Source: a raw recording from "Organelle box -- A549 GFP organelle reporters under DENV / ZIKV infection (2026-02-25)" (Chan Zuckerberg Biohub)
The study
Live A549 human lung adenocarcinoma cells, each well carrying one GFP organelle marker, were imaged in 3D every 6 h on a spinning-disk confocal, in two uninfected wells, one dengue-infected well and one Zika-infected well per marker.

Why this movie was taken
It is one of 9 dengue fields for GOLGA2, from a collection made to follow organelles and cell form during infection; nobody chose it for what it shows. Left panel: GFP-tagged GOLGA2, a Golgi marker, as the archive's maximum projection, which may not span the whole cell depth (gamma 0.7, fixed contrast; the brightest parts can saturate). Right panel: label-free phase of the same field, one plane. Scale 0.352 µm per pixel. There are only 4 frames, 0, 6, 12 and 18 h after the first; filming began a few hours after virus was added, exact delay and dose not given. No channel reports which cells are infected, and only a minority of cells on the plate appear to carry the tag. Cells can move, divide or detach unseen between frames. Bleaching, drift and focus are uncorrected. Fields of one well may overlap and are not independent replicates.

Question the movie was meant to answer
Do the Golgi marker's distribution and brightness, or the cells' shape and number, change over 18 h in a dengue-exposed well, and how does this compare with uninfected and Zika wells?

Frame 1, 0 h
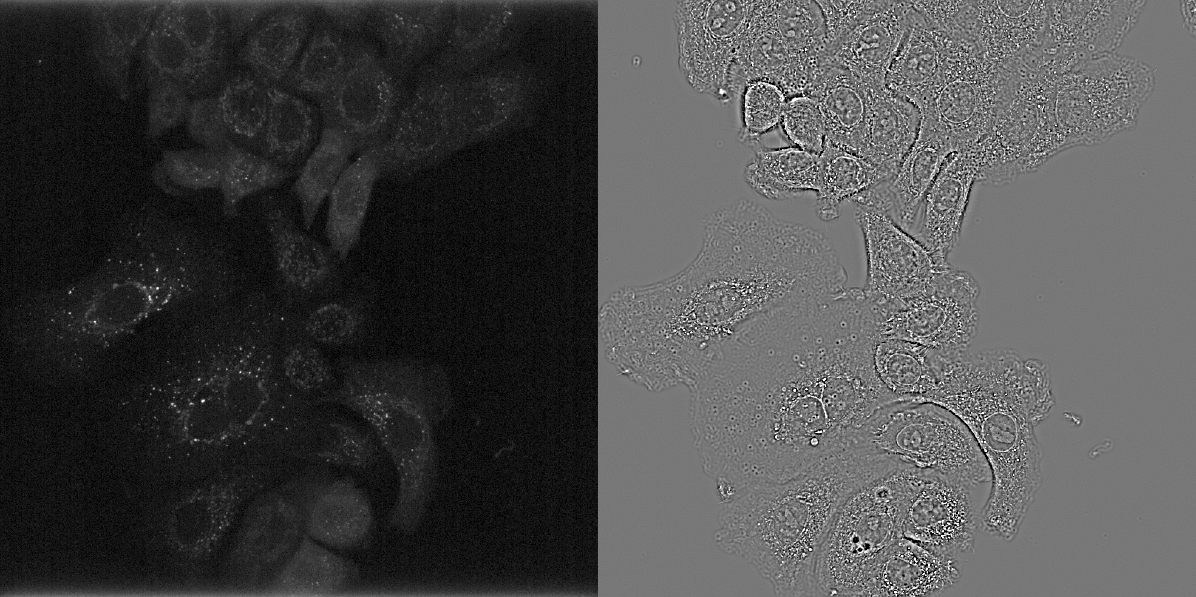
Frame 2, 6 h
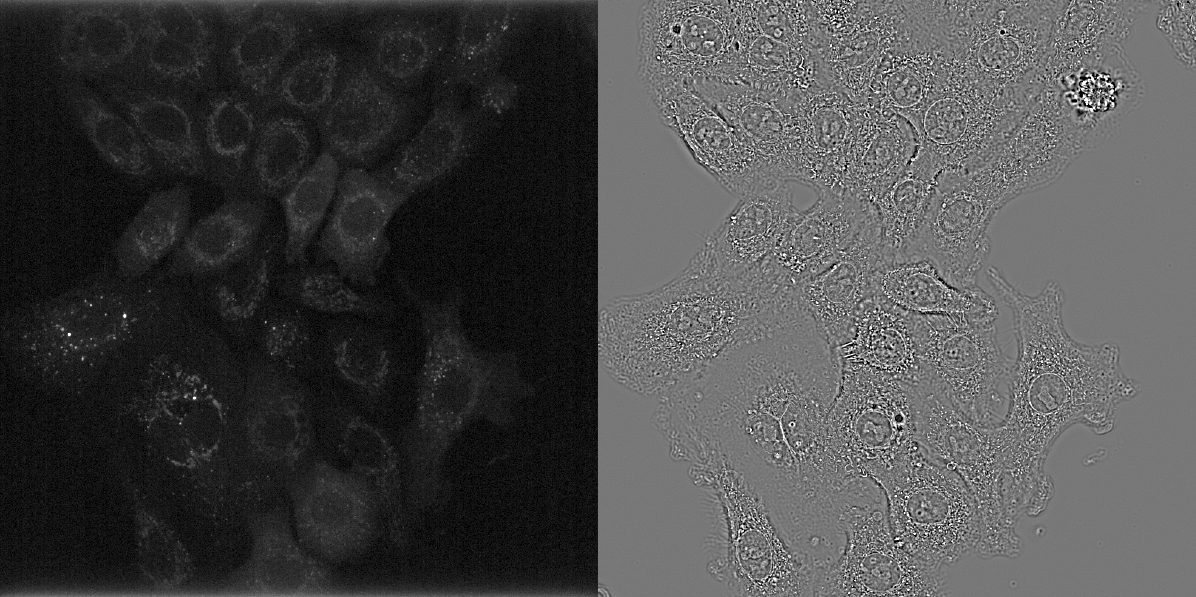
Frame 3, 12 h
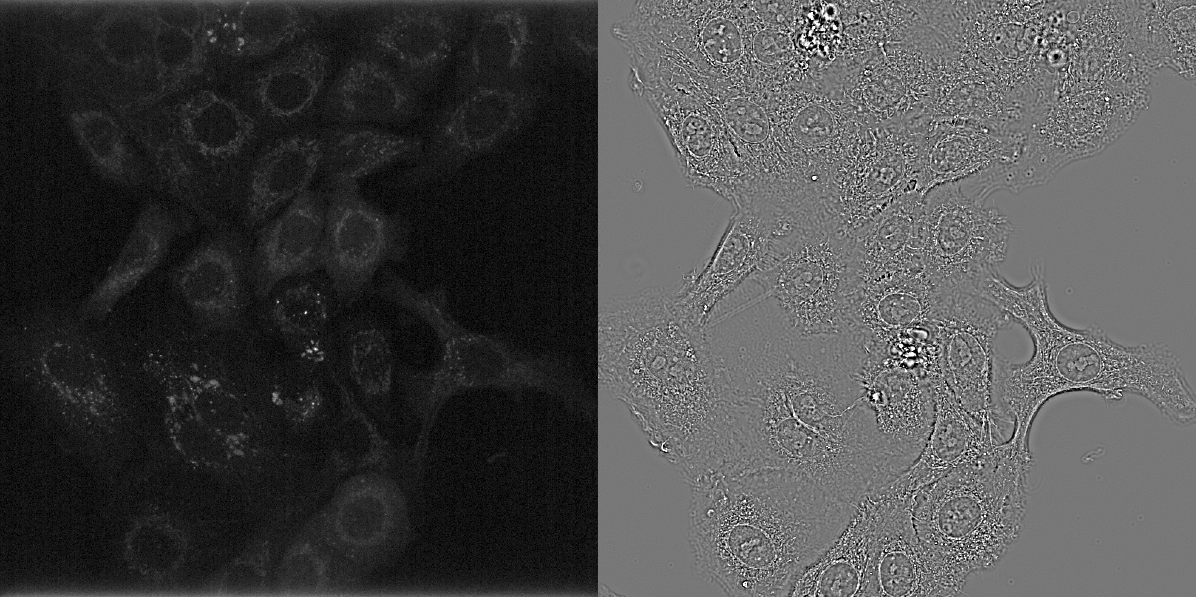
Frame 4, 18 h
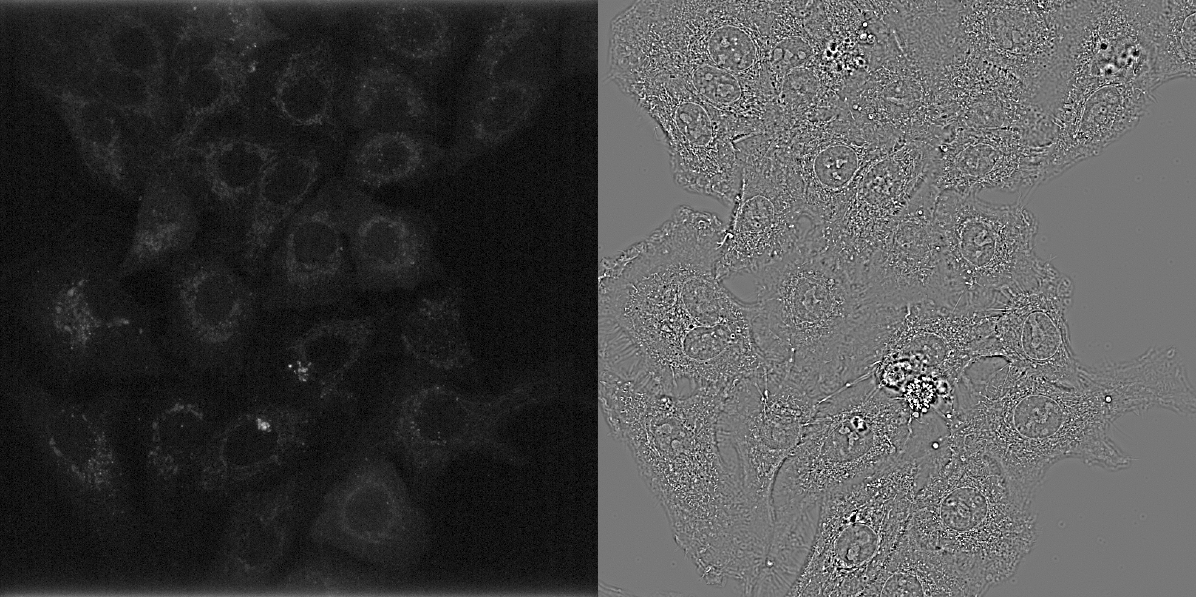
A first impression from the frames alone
Possible engulfment of a corpse fragment: phase-dense inclusions coincide with the brightest GOLGA2-channel clump. Seen: small round phase-dense bodies sit among the small cells at 6 h. At 12 h a bright phase-dense inclusion lies at a small cell's edge below a new blebbed corpse. At 18 h the brightest clump (about 9 µm², notes) coincides with phase-dense inclusions over or beside a nucleus. Established: epithelial cells can clear apoptotic neighbours. Inference: the label may be acquired from a dead cell rather than being the host's Golgi, so a bright juxtanuclear clump could be misread as a compact Golgi. If the corpse was infected, uptake could also deliver viral material, though nothing here shows that.

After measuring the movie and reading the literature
Golgi-channel clumps sitting on corpse-like bodies
In one dengue-exposed field, two small dense bodies in or on living lung-cancer cells coincide with bright Golgi-channel clumps like those in a nearby dead cell, so they may be pieces of dead cells rather than the living cells' own Golgi, but uptake was not tested and nothing links it to dengue.

The decisive tests are missing. One phase plane and a fluorescence projection cannot tell a swallowed fragment from one lying on top, and no marker identifies death, GFP or infection. Projection can itself create overlap: in the Zika field a corpse-like body coincides with a bright Golgi that was already there.

What is seen is narrow. Two dense bodies, at 12 h and 18 h, coincide with bright Golgi-channel clumps within about 1 µm. The 18 h clump is the field's largest, 12.5-13.3 µm², unsaturated, within a nuclear outline. Random placement gives such coincidence 2-4% of the time in those frames. The third part of the observation fails as a precursor: the 6 h bodies are unlabelled, and similar ones exist at 0 h.

Several results go against a story of a fragment passed to a neighbour and carried inward. The two inclusions cannot be called one object: summed signal goes from 23 to 44 while the nearby corpse stays near 46. Of about 14 compact dense bodies in or on living cells across six movies, only these two carry a strong clump; the closest look-alike, in another dengue field, has none. Such bodies can therefore be present without the label, which keeps formation inside the host alive.

Dead-cell debris is still the better guess for these two. They resemble the adjacent corpse in density and clump brightness. Corpse-like bodies carried strong clumps in 14 of 22 sightings in three dengue fields of one well; sightings repeat objects and were scored by eye. The other 8 were weak or dark, including one touching a labelled corpse. One sequence, in DENV6, fairly cleanly shows a cell with fine puncta followed by a dense body with coarse clumps; a second, in DENV0, is ambiguous. Whether the signal is GOLGA2-GFP or autofluorescence is open.

I put debris at 65%, split 35% taken up and 30% on the surface, formation inside the host at 25%, and the host's own Golgi overlapped by debris at 10%. These are judgements.

No dengue link can be drawn: one infected well, and no blebbed corpse in the two uninfected fields to compare.

There is no source paper. Epithelial clearance of apoptotic cells is established, with internalisation proved, and autofluorescent material misread as engulfed cargo is published. What is left is a caution: check for phase-dense bodies before scoring a compact Golgi, and cut orthogonal slices through the archived 3D stacks first.

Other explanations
1. Debris on the apical surface (about 30%, part of the 65%). For: the 18 h body overlaps the nucleus in projection. No test separates it from uptake.
2. Body made inside the host, e.g. autolysosome or residual body with autofluorescence or trapped tag (about 25%). For: compact dense bodies occur in living cells without corpse contact being evident, at 0 h and 6 h here and in dengue and uninfected fields; the 6 h cell could be the later host. Against: those bodies are unlabelled.
3. Host's own compact Golgi under or over debris (about 10%). For: ZIKV4 shows a corpse-like body coinciding at 12 and 18 h with a bright Golgi already there at 6 h. Against: at 12 h the host has a separate crescent of puncta, and the clump matches the dense body in both frames.
4. Autofluorescence of dead or digested material instead of GFP: a question of signal identity that cuts across 1 and 2; not excluded. Against a universal effect: corpse B at 18 h is nearly dark (17.0 against 46.8 for corpse A). For: precursor-like cells were at the dim, possibly untagged level.
5. Registration or saturation artefact: unlikely. Projection overlap is not excluded: it is rivals 1 and 3.
6. Dengue effect: no evidence; one well, no infection channel.

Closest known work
Nearest opened: PMC5158079. MDCK epithelial cells engulf annexin V-positive apoptotic cells, shown with orthogonal confocal sections. Same: epithelial cells clearing corpses. Differs: internalisation proved; bacteria, not dengue; no Golgi marker. Left as new: only the possible misreading of corpse signal as compact Golgi, which is unproved here.
PMC7448217 (opened): airway epithelial cells engulf apoptotic cells. Differs: primary cells and an uptake assay.
PMC10624656 (opened): lipofuscin-like autofluorescence, including at 488 nm, confounds engulfment measurements in microglia. Same: misread intracellular clumps. Differs: brain tissue.
PMC5712531 (review, opened): follicle cells take up fluorescent germline markers from dying cells. Differs: Drosophila.
PMC6092379 (passages opened): autofluorescence rises in stressed cells, mainly bacteria; background for rival 4.
PMC7160038, PMC7589415 (not opened; search summaries): overexpressed golgins form condensates; another route to bright clumps, untested.

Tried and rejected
Labelled precursor at 6 h: rejected. One inclusion followed from 12 to 18 h: not supported. Labelled inclusions as a general feature: 2 of about 14, both in this movie. DENV0 as a clean dying-cell sequence: withdrawn. Zika as an independent labelled corpse: withdrawn; the strongly labelled body sits on an existing Golgi, and the other two sightings have 7 and 13 bright pixels. Infection contrast: automatic dense bodies with bright signal 26/74 dengue, 3/7 Zika, 2/28 uninfected, but the detector includes granular living cells, cell edges and vesicles; the gallery shows the large uninfected hits are granular living cells, not corpses. Rejected as dengue evidence. Saturation and registration: not the cause.

